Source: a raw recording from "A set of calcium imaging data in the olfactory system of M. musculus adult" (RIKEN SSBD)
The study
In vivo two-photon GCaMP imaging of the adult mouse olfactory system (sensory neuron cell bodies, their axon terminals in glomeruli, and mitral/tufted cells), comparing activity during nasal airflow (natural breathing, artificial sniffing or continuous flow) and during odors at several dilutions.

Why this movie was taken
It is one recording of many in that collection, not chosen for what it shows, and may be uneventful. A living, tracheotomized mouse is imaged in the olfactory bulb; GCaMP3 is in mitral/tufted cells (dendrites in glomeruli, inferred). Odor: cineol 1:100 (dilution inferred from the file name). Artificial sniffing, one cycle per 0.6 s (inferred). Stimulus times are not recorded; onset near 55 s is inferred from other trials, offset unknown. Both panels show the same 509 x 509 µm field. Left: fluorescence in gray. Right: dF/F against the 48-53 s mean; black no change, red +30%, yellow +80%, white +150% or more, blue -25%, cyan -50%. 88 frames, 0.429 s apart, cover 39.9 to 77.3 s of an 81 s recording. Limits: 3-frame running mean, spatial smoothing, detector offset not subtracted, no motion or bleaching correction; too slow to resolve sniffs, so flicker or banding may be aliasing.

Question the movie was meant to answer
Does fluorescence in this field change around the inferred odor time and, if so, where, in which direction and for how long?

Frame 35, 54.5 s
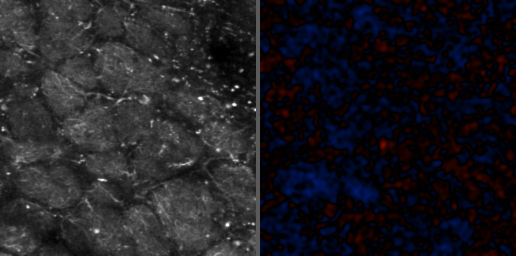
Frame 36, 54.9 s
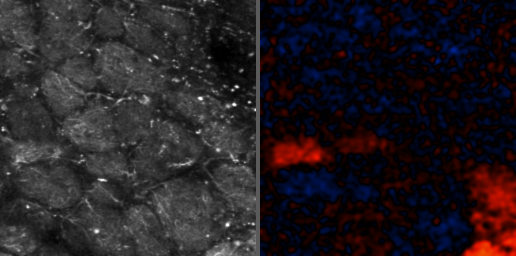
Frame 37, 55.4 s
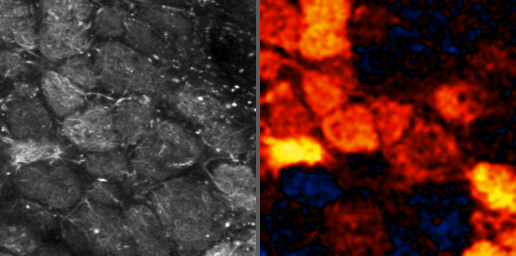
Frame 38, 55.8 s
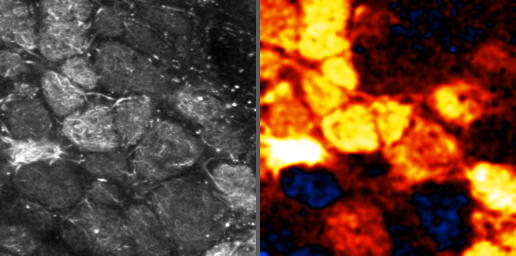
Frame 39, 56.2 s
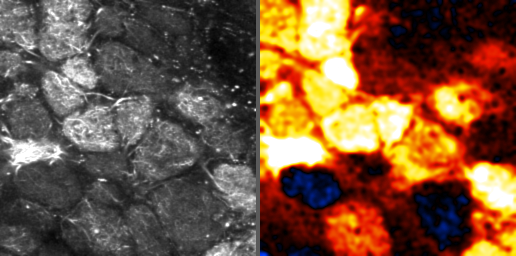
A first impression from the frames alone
Neighbouring glomeruli with similar peaks then part company within about 2 s. Seen: both glomeruli exceed 100% by 56.2-56.7 s. The right-hand one then falls from about 145% to 30%, mostly between 57.5 and 59.7 s, while its neighbour keeps about 70% of its peak. The boundary follows their seam, and the notes say both repeats show it. Bleaching or focus change should not respect that seam. Inference: receptor adaptation, presynaptic GABA-B inhibition of the axon terminals, or growing inhibition of the tufts differs between the two. The fast loss comes after the peak and is partly step-like, which suggests recruited inhibition as well as simple exponential adaptation.

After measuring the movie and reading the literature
Adjacent glomeruli adapt to one odor differently
Two touching odor-processing units in one mouse's olfactory bulb both light up strongly to the same smell, but in 3 of 3 repeats one fades to about a tenth of its peak within roughly five seconds while its neighbour keeps about half; why they differ was not tested.

What was not tested comes first: sensory input, drugs and other dilutions are absent, so the cause of the difference below is unknown, and all data are from one field of one animal.

In the olfactory bulb each glomerulus gathers axons of one receptor type onto its own mitral and tufted cells. Two glomeruli that touch in the centre of this field respond strongly to cineol and then diverge, in 3 of 3 trials. In the main movie the left one peaks near 121% and holds 79% dF/F at 59.7 s and 62% at 62 s; the right one drops to 36% and 14%. Right-hand half-times are 1.5-1.7 s against 5-6.6 s on the left. Retention changes over about 14 um at the seam, with non-overlapping pixel distributions. Of 12 strong responders, the right one is the least sustained in every trial. A weak responder at upper right also fades quickly, so such fading is not unique.

Two details of the first reading need correction. The right-hand peak is clipped by the colour scale and is about 25% higher than its neighbour's. And no abrupt step is seen: an exponential suffices in the two repeats, while in the main movie a broad sigmoid, about 1.3 s wide, fits better. Frame averaging could blur a short step, so the reader's argument for recruited inhibition is weakened, not disproved.

Ordinary artefacts do not explain it. Movement stays below half a pixel; neuropil subtraction leaves the difference; the decline, 2.15-2.58 s from 80 to 25%, is slower than the 0.43-1.72 s seen at odor offset in the other 11 glomeruli, though the right one's own offset is too small to time.

The best description is glomerulus-specific adaptation to a steady odor. Response size does not predict it (rho -0.21 to -0.31 across 12 glomeruli, none significant). Inherited sensory adaptation is my leading cause, about 50%, resting on published work: glutamate input to mitral/tufted dendrites already shows adapting and sustained glomeruli and matches their calcium (PMC8059884). Recruited inhibition is close behind, about 35%: one glomerulus here grows slightly more suppressed through the odor in 3 of 3 trials, and drugs that block glutamate transmission reduce adaptation elsewhere (PMC8578712). Bulb output can also adapt beyond its input (PMC8474650).

The source paper was not available, so whether it plots these traces is unknown. This is a real, repeatable and clean example of a known phenomenon; only the particular pair is new.

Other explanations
1. Recruited bulbar inhibition (GABA-B on axon terminals, or GABA onto tufts), about 35% as main cause, and may add to rival-free adaptation. For: in 3 of 3 trials a suppressed lower-left glomerulus goes more negative through the odor (56-57.5 s to 61-66 s: -4.4 to -9.0, -0.3 to -6.0, +1.8 to -3.4%), returning near zero after offset in 2 of 3 (baseline SD 2.3-2.8%, so small); the main-movie shoulder fits a delayed onset; glutamate blockers reduce adaptation in many pairs (PMC8578712); bulb output can adapt more than input (PMC8474650). Against: no abrupt step in any of 3 trials. That does not exclude it.
2. Intrinsic mitral/tufted fatigue or depolarisation block, about 5%; untested.
3. Falling local odor concentration below R's threshold, about 7%. For: R starts one frame later in 2 of 3 trials, as if less sensitive. Against: R's peak is higher than L's, and 11 of 11 other strong responders keep more at 66 s. A global fall alone is excluded by the glomeruli that stay up until about 67 s.
4. Focus, bleaching, motion, clipping, neuropil or smoothing, under 3%: checks.
5. Sniff aliasing: ripples only, not a tenfold monotonic fall (reasoning).

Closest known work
Nearest: PMC8059884 (opened, passages), Moran et al. 2021. Same: mouse mitral/tufted dendrites, two-photon, artificial inhalation, the same odor giving different temporal patterns in different glomeruli, adapting and sustained; more adaptation at the highest concentration; glutamate and calcium correlated. Differs: mainly glutamate sensors, shorter presentations (4 s in the concentration series), shared borders not stressed in the passages read. Left as new: only this example, a cineol pair meeting at a seam with measured half-times in 3 trials.
PMC8578712 (opened, passages): GABA-B and glutamate blockers; GABA-B block raises input strength without changing single-inhalation timing; glutamate blockers reduce slow adaptation.
PMC8474650 (opened, passages): bulb input v output adaptation over repeated 3 s odors; heterogeneous output.
PMC4585128 (opened, passages): glomerular habituation after 30 s odor attributed to the periphery.
PMC11908152 (opened, passages): heterogeneous M/T glomeruli across concentrations.
Lecoq et al. 2009 (PMC6666444): not in the open collection; known only as cited in checks.

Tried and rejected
Rejected as cause: clipping (it hides R's height), neuropil and offset, motion, indicator-limited decay for the other 11 glomeruli. The reader's refuting condition, identical decays after subtraction or absence in repeats, was not met.
Rejected claim of mine: bigger responses adapt more. Not supported with all 12.
Narrowed claim of mine: 'a single exponential fits'; true in 2 of 3 trials, a sigmoid is better in the main one.
Narrowed: 'all other responders lie above R'; true of 11 of 11 other strong responders (over about 50%). One weak responder (upper right, ROI-mean peak 15-16% in the two trials listed) also fades to a few percent, e.g. 0.13 of peak at 62 s and about zero at 66 s in the main movie, so rapid fading is not unique to R.
Resting brightness v retention: rho 0.15 and 0.38, n.s. in the two trials that I could read.
Could processing have made it? The movie is a single optical plane (no depth projection), 3-frame averaged and spatially smoothed, an excerpt of 39.9-77.3 s. Averaging shifts both traces alike by under about 0.5 s and softens any step; smoothing widens the seam and mixes the two; the excerpt covers baseline and offset. None produces opposite fates at a border, but averaging limits the statement about steps. The gray rescaling assumes a linear display once gamma is removed, and values for the brightest two glomeruli (29-43% of pixels saturated in gray) are minima at peak.

